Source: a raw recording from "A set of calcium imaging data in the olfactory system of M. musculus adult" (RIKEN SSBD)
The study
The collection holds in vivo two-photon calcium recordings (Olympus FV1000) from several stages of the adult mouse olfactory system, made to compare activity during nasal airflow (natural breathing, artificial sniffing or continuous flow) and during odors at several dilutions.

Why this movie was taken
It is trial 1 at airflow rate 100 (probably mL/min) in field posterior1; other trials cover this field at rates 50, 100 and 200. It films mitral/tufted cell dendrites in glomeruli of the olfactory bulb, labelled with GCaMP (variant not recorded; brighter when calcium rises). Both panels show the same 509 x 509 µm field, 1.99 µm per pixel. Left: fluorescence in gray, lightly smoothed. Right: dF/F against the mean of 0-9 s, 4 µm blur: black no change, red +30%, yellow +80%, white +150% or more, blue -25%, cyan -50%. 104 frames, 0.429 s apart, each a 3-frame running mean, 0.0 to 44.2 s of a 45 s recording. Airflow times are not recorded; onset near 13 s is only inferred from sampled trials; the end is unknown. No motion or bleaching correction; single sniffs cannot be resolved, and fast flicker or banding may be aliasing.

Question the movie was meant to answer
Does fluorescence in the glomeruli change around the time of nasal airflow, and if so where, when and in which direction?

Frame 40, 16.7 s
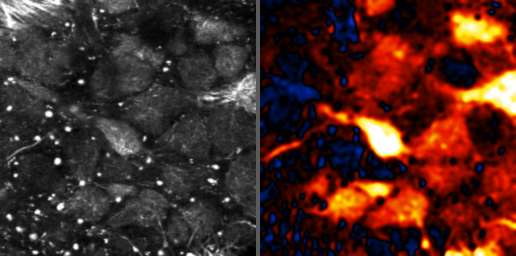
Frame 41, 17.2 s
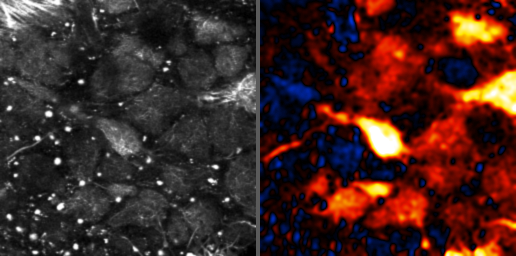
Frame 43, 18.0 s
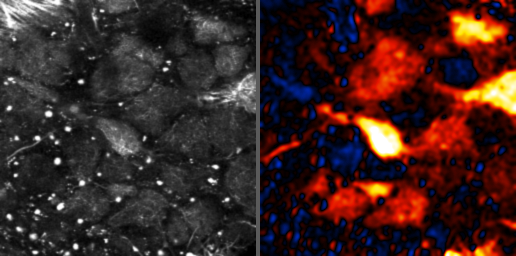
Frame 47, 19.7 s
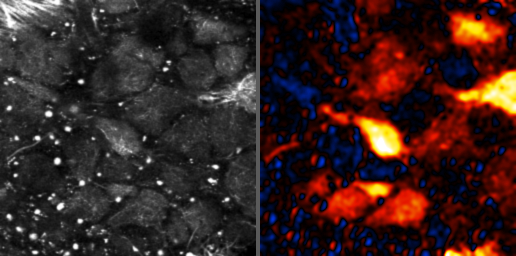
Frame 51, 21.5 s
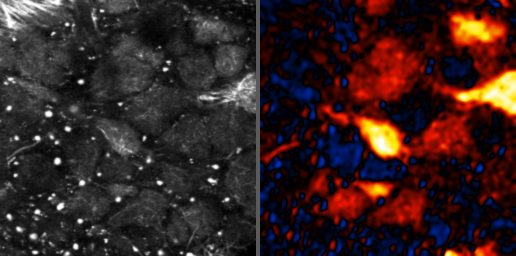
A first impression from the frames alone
The post-response map partly mirrors the response map: driven tufts undershoot while suppressed or weakly driven ones rise. Frames: at 26.2-30.0 s, the tuft right of the central one and the lower-right tuft are faintly below baseline. Meanwhile the dim round, left-central and elongated left territories, which dipped at about 17-24 s, are above it. The dim right-hand tuft, a weak responder slightly negative near 22-24 s, also fills its outline with a faint rise at 27.5-30.0 s. The notes follow single tufts but not this field-wide sign change. Inference: lateral inhibition lifting off weak glomeruli, and lingering self-inhibition or afterhyperpolarization in strong ones, could produce a partial negative image. Exceptions exist: the compact tuft responded by about +45% and still rises later, so the mirror is not complete.

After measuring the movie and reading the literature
Quiet glomeruli brighten as the airflow response ends
As the response to nasal airflow switches off, seven mouse olfactory-bulb territories that had been dimmed or barely driven brighten for several seconds in most of six recordings of one field (37 of 42 cases), while some strongly driven ones dip slightly and others do not, so the late picture is only a loose negative of the response.

What cannot be tested comes first: no movie lacks airflow, flow and breathing times are not recorded, and no drug was used. The stated field-wide mirror, tested at its stated time, is not significant in any of six trials (rho -0.31 to +0.18).

Nasal airflow drives many mitral/tufted glomeruli here, leaves some almost untouched and holds a few below rest. The bright half of the finding is real. Seven weak or suppressed territories in six trials give 42 cases, and 37 lie above pre-flow noise at 26-31 s; four territories do so in every trial, while the elongated left one does so in only three of six. The dim round glomerulus goes from about -6% to between +15 and +23%. Because these outlines were drawn after seeing the late maps, I also chose weak tiles from the other trials only: 67-95% of them rise. Late maps repeat between trials (0.74-0.83 with the main movie by tile), pre-flow maps do not, and edges follow outlines. Unregistered pixels agree, and a three-frame mean cannot create changes lasting many seconds.

The dark half is shallow and partial. The lower-right tuft undershoots in 6 of 6 trials (-4 to -11%); three other strong territories dip by a few percent in 5 of 6; the right-edge tuft never does. The spindle and two neighbours are still decaying. Strong tiles do not average below baseline. A moderate negative relation appears only after removing slow decayers, a post hoc choice, and not at rate 50, or at 40-44 s with all territories.

Release from lateral inhibition is plausible but not shown. Twelve of 13 cases without a prior dip rise anyway, dip depth does not reliably predict rise, and at rate 50 the lower-right tuft is below zero at 20.6 s, before the weak rises. Off responses from receptor neurons or changed breathing fit as well. Focus change remains a lesser rival: sharpness is 3-7% low at the late time, although lower still when the same territories are dim.

The nearest paper opened, PMC3578271, already shows rebound after inhibition and off responses in juxtaglomerular cells for odors. What is left as new is an airflow-driven mitral/tufted version in one field. The probable source, Iwata et al. 2017, could not be opened. I call this a new case of a known kind: a repeatable late map with an overstated mirror.

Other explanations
1) Focus or baseline drift (15% as main cause). For: a repeatable 0.4 px x-shift; lower-left sharpness is 3-7% below baseline at 26-31 s and recovers by 36-44 s, an index also lowered by background brightening since it is divided by mean squared. Against: the shift arises mostly at 13-21 s and stays; sharpness is further down (4-10%) at 18-23 s, when these territories are dim, not bright; rises have glomerular edges; pre-flow maps do not repeat. A no-flow trial would settle it.
2) Off response inherited from receptor neurons, or end of their inhibition: fits rises without a dip; 25%; untestable here.
3) Changed breathing or nasal air when flow ends: fits timing; breathing not recorded; 20%.
4) Blood-flow absorption: dips grow seconds after onset and puncta tend to fall, noisily; against, sharp single-glomerulus edges and rises up to +22%; 7%.
5) Activity-dependent bleaching for the undershoot only (10-15%): it persists to 40 s. Against: lower-right tuft baseline shows no down-trend over trials (26.1-29.1). True trial order is not recorded, which weakens this.
The cause percentages overlap, since 2 and 3 are also genuine neural responses.

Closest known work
Nearest: PMC3578271 (opened at passages). Odor-inhibited juxtaglomerular cells in vivo resume firing at odor end, with rebound above pre-stimulus rate in 4 of 7; separate OFF cells exist. Same: rebound and off responses. Differs: single juxtaglomerular cells and odor. Left as new: the same kind of behaviour in mitral/tufted glomerular territories with airflow, repeated over six trials of one field.
PMC11908152 (opened at passages): mitral/tufted glomeruli; excitation and suppression co-vary across the field (r = -0.67 overall). Differs: odor; passages read measure the response during odor. It cites Economo 2016 (not opened) for selective inter-glomerular inhibition.
PMC8127944 (opened at passages): includes 1 s after odor because inhibition can give rebound in tufted cells, citing Cavarretta 2018 (not opened).
PMC3610170 (opened at passages): sniff bursts at odor end can mimic responses; supports rival 3.
PMC13116878 (opened at passages): airflow shapes basal glomerular activity; no post-flow map in passages read.
PMC8275716 (opened at passages): inhibitory calcium responses; no rebound in passages read. PMC4219419 and PMC4585128 (opened): no match to the terms searched.

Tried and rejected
Field-wide mirror at 26.2-31 s: not significant in 0... i.e. in none of 6 trials, weak by tile, strong tiles not below zero on average. Graded dip-to-rise relation: inconsistent. My first view that only one strong tuft undershoots was too narrow: three others dip slightly in 5 of 6 trials. Could processing make it? The 3-frame mean spans about 1.3 s and cannot make effects lasting 5-15 s; baseline division shares one baseline and would bias toward positive, not negative, correlation; the unregistered pixels show the same values, so registration did not make it. The unsubtracted detector offset biases percent sizes but not sign. Weak ROIs were drawn after seeing the late maps, so tiles selected from other trials were used as an independent check. Puncta as static reference: first version registration-sensitive, second too noisy, so a few percent of focus or absorption change is not excluded. Duplicate frames: none. Hot spot near (148,55): baseline already swings 10-20%, not used.

